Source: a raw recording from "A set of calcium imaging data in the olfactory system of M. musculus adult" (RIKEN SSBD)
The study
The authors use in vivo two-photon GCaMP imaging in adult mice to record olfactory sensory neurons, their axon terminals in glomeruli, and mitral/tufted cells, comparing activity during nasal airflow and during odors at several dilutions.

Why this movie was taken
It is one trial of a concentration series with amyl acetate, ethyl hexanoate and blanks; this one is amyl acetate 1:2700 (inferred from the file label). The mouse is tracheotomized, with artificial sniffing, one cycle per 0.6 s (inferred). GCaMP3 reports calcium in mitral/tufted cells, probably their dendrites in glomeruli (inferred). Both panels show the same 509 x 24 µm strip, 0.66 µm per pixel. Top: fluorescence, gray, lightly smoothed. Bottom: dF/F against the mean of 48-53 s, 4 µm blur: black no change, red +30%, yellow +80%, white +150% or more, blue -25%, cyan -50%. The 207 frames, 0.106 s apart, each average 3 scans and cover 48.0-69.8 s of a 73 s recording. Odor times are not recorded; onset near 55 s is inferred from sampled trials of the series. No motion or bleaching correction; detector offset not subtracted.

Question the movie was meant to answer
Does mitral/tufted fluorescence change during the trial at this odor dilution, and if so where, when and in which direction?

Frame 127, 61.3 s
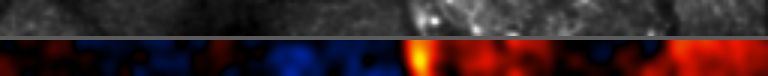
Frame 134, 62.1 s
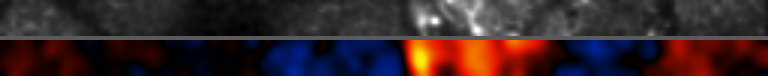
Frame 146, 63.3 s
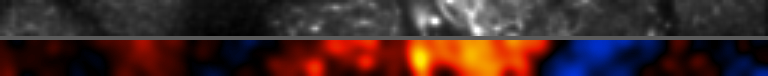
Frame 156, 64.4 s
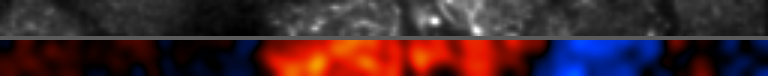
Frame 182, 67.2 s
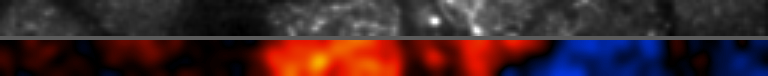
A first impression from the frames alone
Three neighboring sites change state within about 1-2 s, roughly 2 s after the presumed odor end. Between about 62.5 and 64.4 s the frames show the central patch switching on, the far threaded stretch sinking to a lasting 10-18% low with reduced sniff ripple, and the bright margin starting its decay after a plateau. The far low starts first, central excitation follows at 63.1 s, and the margin falls after about 63.6 s. The strongest odor responder is already at baseline, so no new odor pulse is evident. Opposite changes argue against a global brightness change. Lateral inhibition from the central patch, or a shared network switch, is inference.

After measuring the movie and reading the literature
Blocked smell channel restarts after odor; neighbors change separately
After a banana-like odor ended, one smell-processing unit that had fallen silent switched back on while two nearby sites were fading, but this combination appeared in only 1 of 3 trials with the odor, and the restart resembles a published recovery of over-driven nose neurons.

Three tests that would settle this could not be run: repeats at this dilution, a weaker dose (1:8100 refused), and imaging of sensory axons. Cause is therefore inferred.

In this trial a mouse smelled dilute amyl acetate from about 55 to 61 s (times inferred). The first reader saw three sites change at about 62-64 s and suspected lateral inhibition or a shared switch. The changes and their order are real. The link between them is not supported.

The central glomerulus fires a burst, falls 10% below baseline and nearly loses its sniff ripple. It restarts at 62.5-63.1 s, depending on method, first in patches, and climbs to about +80%. A soma-sized spot at its edge leaves its plateau at 63.0-63.7 s. The far stretch breaks downward at 61.7 s (61.0-62.3), before the restart in 99% of bootstraps, and reaches -27%. My first draft called this low mostly a continuation of an earlier decline; the new fit contradicts that. Tissue shifts are 0.2 µm or less. Sharpness falls in the far stretch, so a local focus change there is not fully excluded; a suppressed patch in another trial loses sharpness too.

The combination occurs in 1 of 3 amyl acetate trials and 0 of 4 other movies. At 1:100 and 1:300 the central burst and silence repeat, with no restart by 69.8 s. In both, the edge spot falls without any central change and the far stretch rises at odor end. Post-odor lows occur elsewhere with the central patch silent or unchanged. The simplest reading is one common event, the end of odor, with a separate lag and sign at each site. Against it, the far low is deepest at the height of the restart, so added inhibition in this trial remains possible at about 12%.

The restart fits a published case. PMC11633753 describes mitral/tufted glomeruli that respond briefly to strong odor, drop below baseline and rebound later, with delay growing with strength, and attributes this to depolarizing block in sensory neurons. Here the restart is earlier in the one weakest trial than in the two stronger ones, which agrees, but each dose has one trial. Its sniff phase (-109 degrees) differs from both airflow and two odor-driven glomeruli (-70, -66), so phase does not show that lingering odorant drives it. Inhibition inside the bulb remains at about 30%.

The blank comes from a different field, and the source paper could not be found. I rate this a sound observation, an unsupported coupling, and a known phenomenon.

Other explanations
Lateral inhibition from the restarted patch onto the far stretch and margin. For: opposite signs; the far low is deepest (65.4 s) at the height of the restart; the margin falls 0.3-0.6 s after it. Against: the far break precedes the restart in 99% of bootstraps; the margin falls with no central change in 2 of 2 other amyl acetate trials. Added inhibition in this trial is not excluded. About 12%.
Shared network switch acting on these three sites. Against: they change independently in 2 of 2 other amyl acetate trials. About 4%.
Inhibition within the bulb, not block in the nose, silencing the central patch. For: only dendrites were imaged. Against: PMC11633753 attributes the same signature to the nose, not bulb circuits (a check abstract); ripple loss fits lost input (inference). About 30%.
Restart unrelated to dose (spontaneous or state change). For: 1 trial. About 10%.
Motion, focus or brightness artefact. For the restart: against, given shifts of 0.2 µm or less and sharp borders; under 2%. For the far low: local focus change about 10%, since sharpness falls there and dimmer pixels change less (-0.16 to -0.29 by brightness; detector offset can also do this).

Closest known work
PMC11633753 (opened, passages read): nearest. Same: mitral/tufted glomerular calcium; strong odor gives a brief response, a fall below baseline and a rebound whose delay grows with strength; attributed to depolarizing block; a hexyl acetate glomerulus in Pcdh21 x GCaMP6f mice shows the drop. Differs: GCaMP6f, 3 s and 60 s stimuli, other odors. Left as new here: amyl acetate under artificial sniffing with GCaMP3, and ripple lost then returning at another phase, a variant in 1 trial, not a new mechanism.
PMC11908152 (opened, passages): non-monotonic mitral/tufted glomeruli, modeled with inhibition. Differs: no post-odor restart in passages read.
PMC3578271 (opened, passages): OFF responses in 2% and inhibited in 11% of 91 responding glomerular regions. Differs: no concentration-delayed rebound in passages read.
PMC6367436 (opened, passages): strong lateral inhibition is scarce and patchy; bears only on that rival.
PMC4585128 (abstract only): habituation traced to peripheral input.

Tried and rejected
Motion: four x ranges registered in five movies, 0.2 µm or less in the main trial (a check failed on a library argument). Apparent left-side shifts up to 0.95 µm at 1:100 and 1:300 coincide with the left glomerulus lighting up; I read them as pattern change.
Far low as a mere continuation of an earlier decline: rejected by my own later fit.
Sniff phase as proof of residual odor: rejected, phases do not match.
Bleed from the bright neighbor: explains the margin's first +0.4, not its slow rise.
Blank as matched control: field correlation with the main movie only 0.33-0.60; weak evidence.
Averaging and display: 3-scan averaging and 0.106 s frames limit timing to about 0.1 s, and sniff ripple (0.6 s) blurs onsets, but neither creates sustained opposite changes; traces come from fluorescence, not the blurred dF/F panel. Offset not subtracted, so percentages are underestimates. A single optical plane cannot tell in-plane from out-of-plane signal. The record stops at 69.8 s, so 'no restart' at stronger doses means none by then.
Amyl acetate 1:8100: refused.

